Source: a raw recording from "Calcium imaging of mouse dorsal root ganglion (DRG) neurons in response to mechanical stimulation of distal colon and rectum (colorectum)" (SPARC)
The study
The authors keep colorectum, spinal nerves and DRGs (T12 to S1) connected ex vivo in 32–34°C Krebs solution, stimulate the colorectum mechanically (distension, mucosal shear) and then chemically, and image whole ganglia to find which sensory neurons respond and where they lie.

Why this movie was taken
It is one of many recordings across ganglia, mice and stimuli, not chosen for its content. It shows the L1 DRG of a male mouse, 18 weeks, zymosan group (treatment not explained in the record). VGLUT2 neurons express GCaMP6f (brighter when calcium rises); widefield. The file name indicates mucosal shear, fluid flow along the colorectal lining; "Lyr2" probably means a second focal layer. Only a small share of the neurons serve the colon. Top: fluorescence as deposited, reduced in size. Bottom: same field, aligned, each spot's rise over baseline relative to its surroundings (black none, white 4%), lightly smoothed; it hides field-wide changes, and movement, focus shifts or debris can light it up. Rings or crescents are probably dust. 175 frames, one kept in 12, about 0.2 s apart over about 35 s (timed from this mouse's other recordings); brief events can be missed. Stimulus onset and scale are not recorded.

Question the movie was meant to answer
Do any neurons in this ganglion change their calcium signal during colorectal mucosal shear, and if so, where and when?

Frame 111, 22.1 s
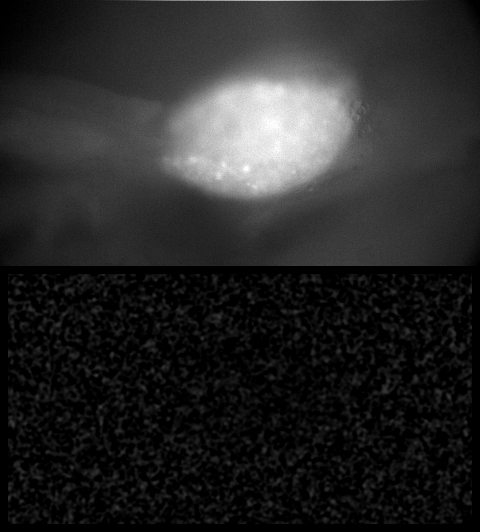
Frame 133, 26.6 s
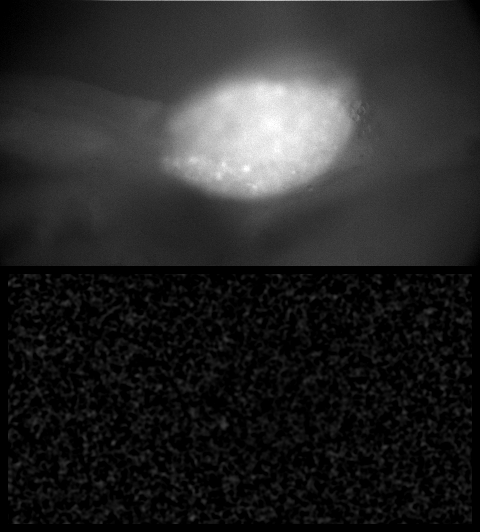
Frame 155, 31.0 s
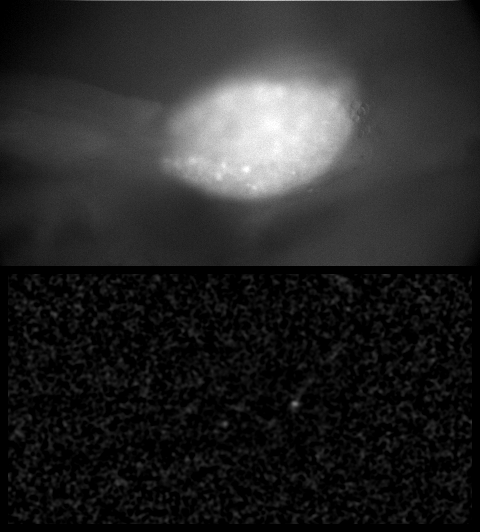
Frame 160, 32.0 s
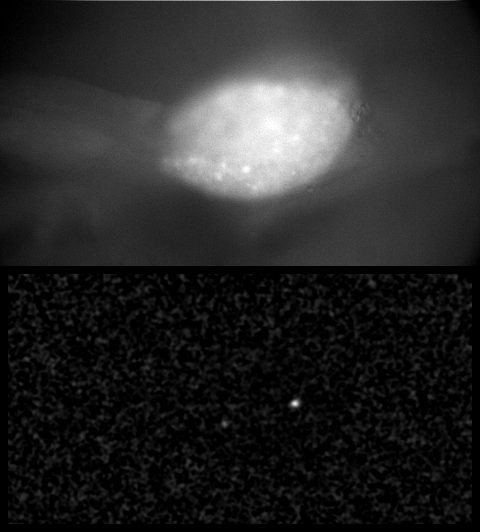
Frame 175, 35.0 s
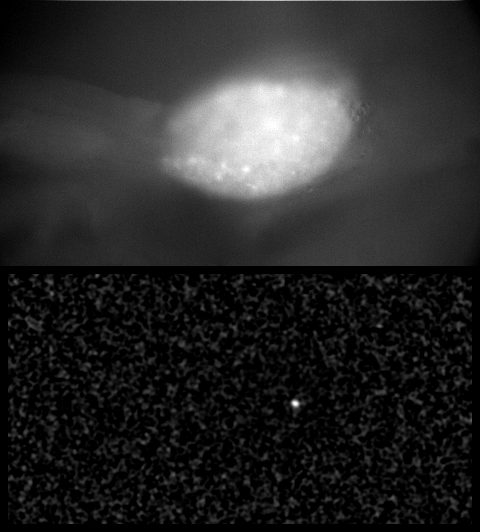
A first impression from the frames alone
The strongest responder may escalate: a faint flicker, a small transient, then a plateau lasting seconds. Seen: this soma is inconspicuous at rest. It gives a small rise at about 27.0-28.4 s, rises again from 30.6 s with a brief level phase near 31.4-31.8 s, then stays high to the end. The very faint deep spot at 21.5-21.9 s, which the notes wanted to see repeated, appears to lie at the same site; it is near the grain, so that link is tentative. Inference: repeated, larger rises suggest slow recruitment, such as summing receptor depolarisation, mediator release in the gut wall, sensitisation or the growth of a burst. A plateau several times longer than clearance in the other cells (about a second) suggests continued spiking, although slow calcium handling in this cell, for example store release, could also hold it up. The record does not show whether shear drives it.

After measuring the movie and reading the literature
Gut-side ganglion neuron's late burst, cause untested
One sensory neuron gave two tiny calcium blips and then a rise lasting to the end of the recording, which began about three seconds after tissue movement calmed; the timing differed in the one other flow recording of that spot, so intermittent firing is the simplest reading, but no test here shows the cause.

What cannot be settled comes first. The files hold no stimulus log, sham flow, nerve block or full-rate trace, and the saline movie was unusable. Cause and mechanism are therefore untested. The claim concerns one neuron in one recording.

Within that limit the first reader saw correctly. All three events exist at one soma-sized spot: a flicker at 21.5-21.9 s (+0.8%), a second small rise at 27.0-28.4 s (+0.9%), and a stepped climb from 30.6 s to about 5%. They survive changes of region size and appear in unregistered frames, so alignment and averaging did not create them. Keeping one frame in 12 could hide spikes but not produce the long rise. The display file clips up to 12 of the 37 pixels late on, so its final height is a lower bound and the cell cannot be called the strongest.

Two parts of the reading weaken. The first two events are equal in size, so this is not a steady escalation. And duration is not special: 17 of 19 active sites, chosen for brightness, have an event of at least 3 s.

Tissue movement gives a likely stimulus clock, about 5.4 to 27.6 s in both shear runs, supported by one Lyr1 neuron that switches on and off with it. By that inferred clock the long rise starts about 3 s after flow ends. In the other shear run, a spot within about 1 px blips before movement and then rises mid-flow, decaying afterwards. Seven of 19 active sites are active before movement. Intermittent firing, with summing calcium transients, is thus the simplest reading, at about 55%. Summation above 0.5 Hz is established in this preparation (PMC7991386).

Evidence against that reading deserves equal weight. The site has long rises in 2 of 2 shear runs and none in 2 of 2 distension runs, as a shear-sensitive cell might. The main-movie events come only late in presumed flow or after it. Five of 16 shear sites have an onset 8-20 frames after movement ends, against 0 of 3 distension sites, though about three are expected by chance and one is a threshold re-crossing. The blips are also smaller than published single-spike signals (PMC6513768). Slow shear recruitment keeps about 22% and an off-response about 12%.

The nearest known paper opened is PMC11017743, which shows spike-driven ongoing activity in inflamed skin afferents; PMC3791392 shows ongoing transients in stretched colon endings. What remains new is one more example, in an L1 soma. Repeated timed flow, sham trials and a nerve block would decide it.

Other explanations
1. Slow or late shear-driven recruitment (about 22%). For: long rise in 2 of 2 shear runs and 0 of 2 distension runs. Against: onset 12.6 s after movement onset in Lyr1 versus about 25 s in main; a blip before movement in Lyr1; the two blips in main are equal and return to baseline.
2. Off-response to flow ending or emptying (about 12%). For: onset 3 s after calm; 5 of 16 shear sites have an onset 8-20 frames after movement end. Against: 1 of those 5 is the Lyr1 site re-crossing threshold on a decay, and 3 are in T12, where frame 143 as flow end is a guess; about 40 shear onsets spread evenly would give about 3 in that window, so 5 is no clear excess (my arithmetic). Lyr1 falls at the same moment.
3. Slow calcium handling or store release alone (about 5%). Against: stepped climb, and blips at the same site clear in about 1-2 s. Untested.
4. Artefact: about 2% for the late rise, about 10% for each blip. Averaging did not create them: they are in raw, unregistered frames. Clipping distorts only the late height.
5. Overlapping neurons at different depths (about 5% within main; about 20% for the Lyr1 identity).

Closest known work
NEAREST: PMC11017743 (opened): DRG imaging shows ongoing transients in inflamed mice, 31.5% of neurons versus 10.2% in controls, 91.9% of transients blocked by lidocaine on the nerve. Same: irregular activity without a stimulus. Differs: skin, in vivo, GCaMP6s, CFA.
PMC7991386 (opened): same lab, preparation and stimuli; summation shown. Differs: responders only, no late firing in the passages read.
PMC6513768 (opened): same approach in L5-S1; recovery 1-2 s, more than 3% per spike, few spikes per stimulus.
PMC3791392 (opened by keyword only): ongoing, TTX-sensitive calcium transients in stretched mouse colon spinal-afferent endings. Same: ongoing firing of colon afferents. Differs: endings, maintained stretch.
LEFT AS NEW: only this one L1 soma's blip, blip, then long rise with its late timing; the kind of activity is known.

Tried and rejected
- Sensor row, motion, ROI choice, registration: none removes the events.
- Clipping: found; it limits late amplitude and ranking, not the presence or timing of events.
- Lyr1 and Lyr2 as simultaneous cameras: frame-to-frame motion uncorrelated at lags -4 to +4; treated as separate runs.
- Lyr2 distension spot (146,283) as the same cell: a different site, about 15 px away, active before stimulation.
- Earlier bumps near indices 24 and 67: within the null.
- T13 saline as control: unusable.
- 1-in-12 excerpting: cannot create a 23-frame rise, but hides single spikes and can alter the apparent length of the 3-frame flicker.
- Literature searches for delayed or off-responses in colonic DRG imaging: none found, not proof of absence.

